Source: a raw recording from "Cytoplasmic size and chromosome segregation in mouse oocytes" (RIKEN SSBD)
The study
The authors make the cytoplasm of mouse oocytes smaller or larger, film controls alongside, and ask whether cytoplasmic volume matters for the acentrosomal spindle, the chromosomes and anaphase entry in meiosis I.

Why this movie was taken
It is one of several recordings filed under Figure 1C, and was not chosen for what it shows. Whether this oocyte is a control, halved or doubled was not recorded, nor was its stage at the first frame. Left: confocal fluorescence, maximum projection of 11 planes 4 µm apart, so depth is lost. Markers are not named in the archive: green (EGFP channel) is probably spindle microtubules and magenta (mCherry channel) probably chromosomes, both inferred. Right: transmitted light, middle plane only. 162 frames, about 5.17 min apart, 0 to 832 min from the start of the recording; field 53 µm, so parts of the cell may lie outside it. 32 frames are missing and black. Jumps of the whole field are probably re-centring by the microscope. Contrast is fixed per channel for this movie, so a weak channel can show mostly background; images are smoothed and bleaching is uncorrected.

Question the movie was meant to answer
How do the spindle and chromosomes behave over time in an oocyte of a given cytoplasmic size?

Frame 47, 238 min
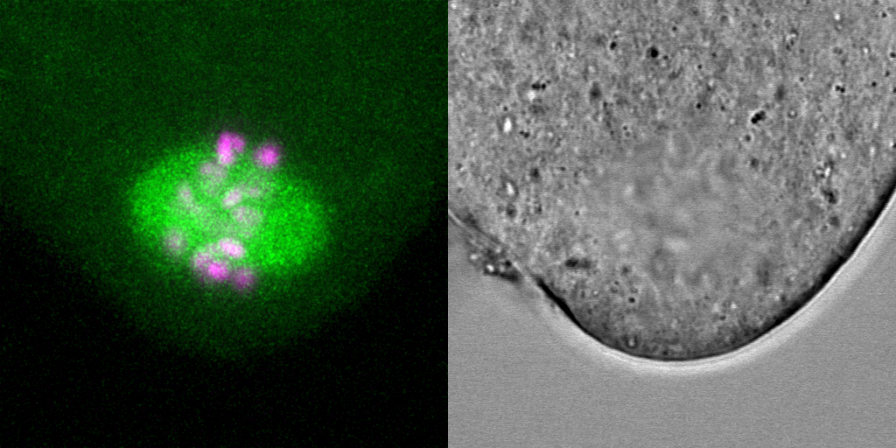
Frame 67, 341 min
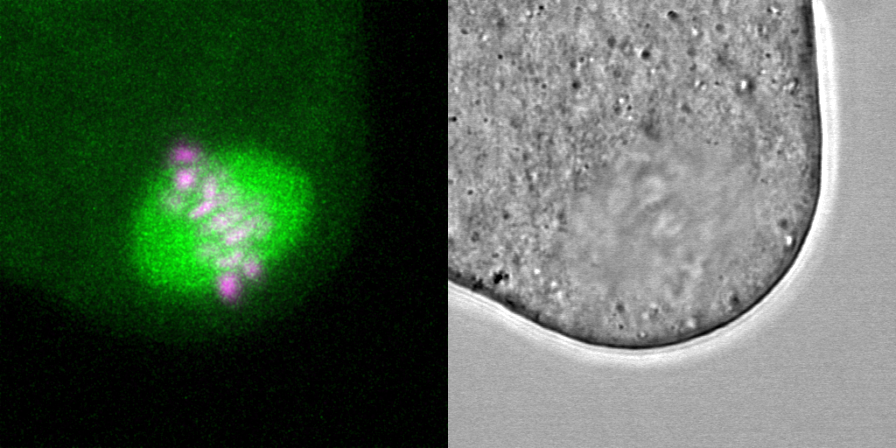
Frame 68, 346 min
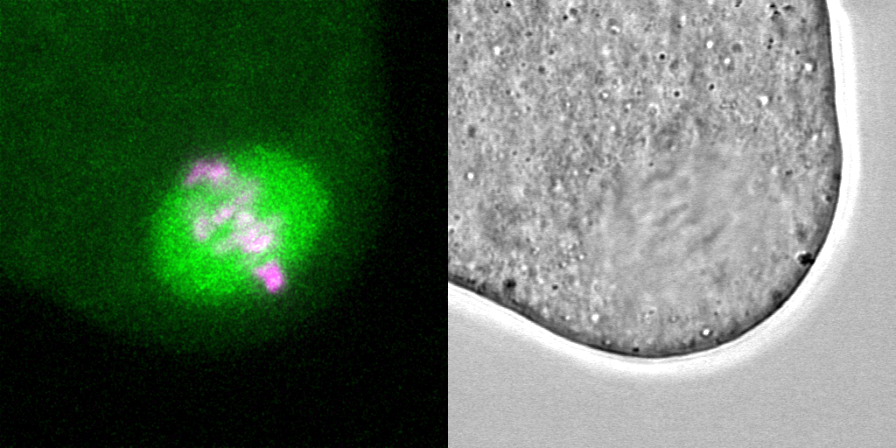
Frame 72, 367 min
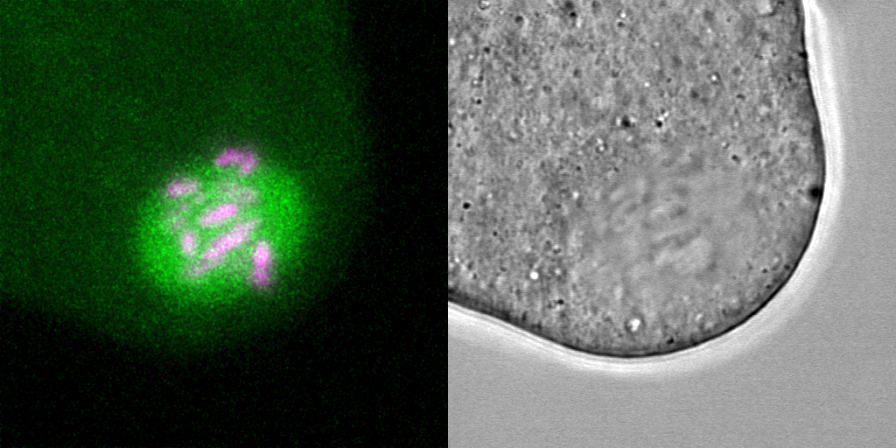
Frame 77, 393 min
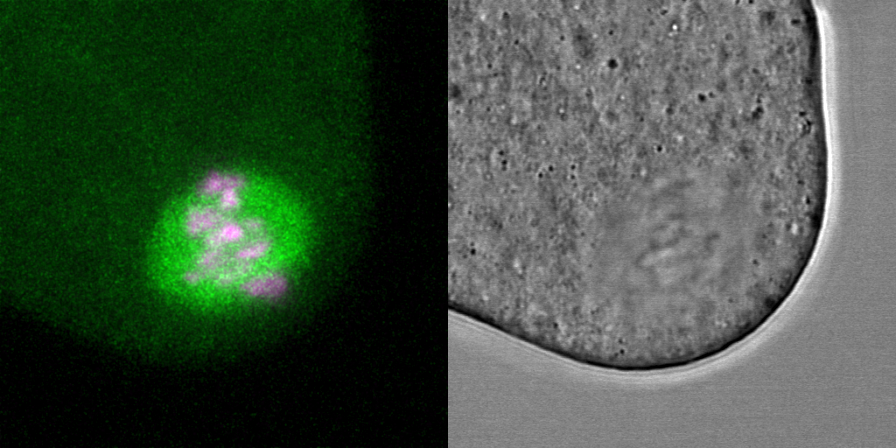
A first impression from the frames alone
The spindle approaches the cortex side-on, belt edge first, and keeps this orientation for hours. Seen: from about 212-238 min the long axis lies roughly parallel to the nearest cortex. At 331-346 and 470-496 min the two poles point along the flanks of the curved cortex, and the edge of the chromosome band faces its apex. Between 238 and 305 min the apex turns by very roughly 45 degrees and the spindle axis turns with it, keeping the relation. Established: the mouse meiosis I spindle normally moves along its long axis with one pole leading, which sets up a small polar body. Inference: the set was carried sideways by cell reshaping or bulk flow, or the pole-leading actin-driven movement did not engage. A spindle that never points a pole at the cortex could also be linked to the missing division. The notes measured distance but not this orientation.

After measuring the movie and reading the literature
Spindle lies side-on near cortex; siblings do too
In this mouse egg cell the division spindle lies side-on to the nearest visible cell edge for hours, but most of its approach came before it had a clear long axis, and two of two sibling cells that divided also held their spindles side-on first.

What could not be tested comes first: depth is lost, so the 3D angle to the truly nearest cortex is unknown; actin was not labelled; and an attempt to detect whole-cell rolling from cytoplasm texture was uninformative, although it recovered a synthetic rotation.

In mouse meiosis I the spindle usually moves to the cell edge with one pole leading (PMC6168559). The first reader saw this oocyte's spindle come in with its chromosome belt leading, hold that posture for hours, and linked it to the missing division.

The posture is real in this cell. In 45 of 45 usable frames between 41 and 98 the axis lay more than 60 degrees from the direction of the nearest in-plane cortex (median 80), at every threshold tried; the chromosome band gave 77. After frame 99 the two measures disagree. Axis and cortex direction each turned 60-70 degrees, but frame-to-frame coupling is weak (r = 0.25). The belt faces the apex clearly only in later frames.

'Approaches side-on' is mostly wrong for this cell. The chromosomes were 26 um from the edge at frame 27 and 14.7 um at frame 41, a period in which the green mass was nearly round without a steady axis. Only about 4 um more was closed side-on, over nearly five hours.

The siblings speak against the proposed consequence. Two of two that divided were side-on before anaphase (medians 76 and 76 degrees, about 105 and 180 min). One approached side-on from 21 to 12 um while clearly elongated; the other stayed 16-19 um away. The third, undivided at frame 200, was pole-on for long periods. The dividing siblings thus meet the reader's refuting condition in projection, with one caveat: in the approaching sibling the chromosome measure supports side-on in only half the frames. Four cells of unrecorded size class give no rate.

Projection could hide a pole facing cortex above or below. It is unlikely to create the in-plane side-on angle, since tilt makes the axis more perpendicular to the in-plane normal. Smoothing and missing frames do not affect a posture held over 45 frames.

Cortical, non-perpendicular meiosis I spindles in untreated oocytes are already in print (PMC6168559). What is added is one long time course. The source abstract does not mention orientation; its full text was unavailable. The finding is a real posture, a partly wrong account of how it arose, an untested cause, and a consequence that the few siblings contradict. Interest is low.

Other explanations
1. Pole-leading actin-driven migration failed to engage (about 15%). For: no pole leads; little approach after bipolarity. Against: only about 15 um was left when the axis appeared; a sibling that approached side-on divided. Needs actin label; untested.
2. Reshaping or bulk flow carried the set sideways (about 15% as main cause; plausible contributor to the co-turning). For: outline and axis change together over frames 44-62. Against: most approach precedes the sharpest reshaping. A test for whole-cell rolling by rotating cytoplasm texture recovered an 8 deg synthetic turn, but real successive frames correlated only 0.20-0.32 and gave scattered angles (-14 to +17), so it is uninformative. Flow not measured.
3. Projection: nearest cortex above or below (about 15%). For: depth is lost. Against: the transmitted edge is sharp beside an in-focus spindle, and tilt out of plane makes the axis more perpendicular to the in-plane normal. Does not exclude a pole facing cortex in depth.
4. Steric forcing: low at 13-15 um, possible after about 470 min at 10-11 um with half-length 9-10 um.
5. Chance: a persistent posture is one draw per cell; a random in-plane angle exceeds 60 deg one time in three, so 3 of 4 cells is only weak evidence for a preference.

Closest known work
Nearest: PMC6168559 (passages opened). Live mouse meiosis I. It calls pre-anaphase migration pole-first and most spindles perpendicular at anaphase onset, but also describes untreated cortical non-perpendicular spindles (theta >10 deg; n = 14, mean midzone-to-cortex 7.1 um, against 23.8 um for 16 perpendicular), which furrow at the nearby cortex and divide near-symmetrically or, with protrusion, asymmetrically. It also cites earlier findings of a parallel metaphase I spindle. Same: cortex-close spindle, not pole-on, in normal oocytes. Left as new: the hours-long time course, the closing of distance before bipolarity, and no anaphase by 832 min in one cell.
PMC3179692 (passages opened): meiosis II spindle parallel to the cortex, rotating during polar body extrusion; different division.
PMC3256179 (passages opened): meiosis I migration after assembly; nothing on side-on approach in the passages returned.
PMC8448345 (abstract only): meiosis II spindle held close and parallel to the cortex.
PMC3128265 (abstract only): Spire and formin-2 in spindle positioning.

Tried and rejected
Unsigned-curvature apex measure (14-30 deg) picked concave shoulders by eye; replaced by a convex-only measure. Spindle-mask distance at frames 27-28 (30.9 um) relies on weak green signal at envelope breakdown and overstated the early approach; replaced by chromosome centroids. other2 outlines before frame 51 dropped. Post-anaphase angles in other3 and other4 not used. Texture-rotation test for rolling gave no answer. Single-plane radii of about 35-36, 31 and 29 um were not used to assign a size class.

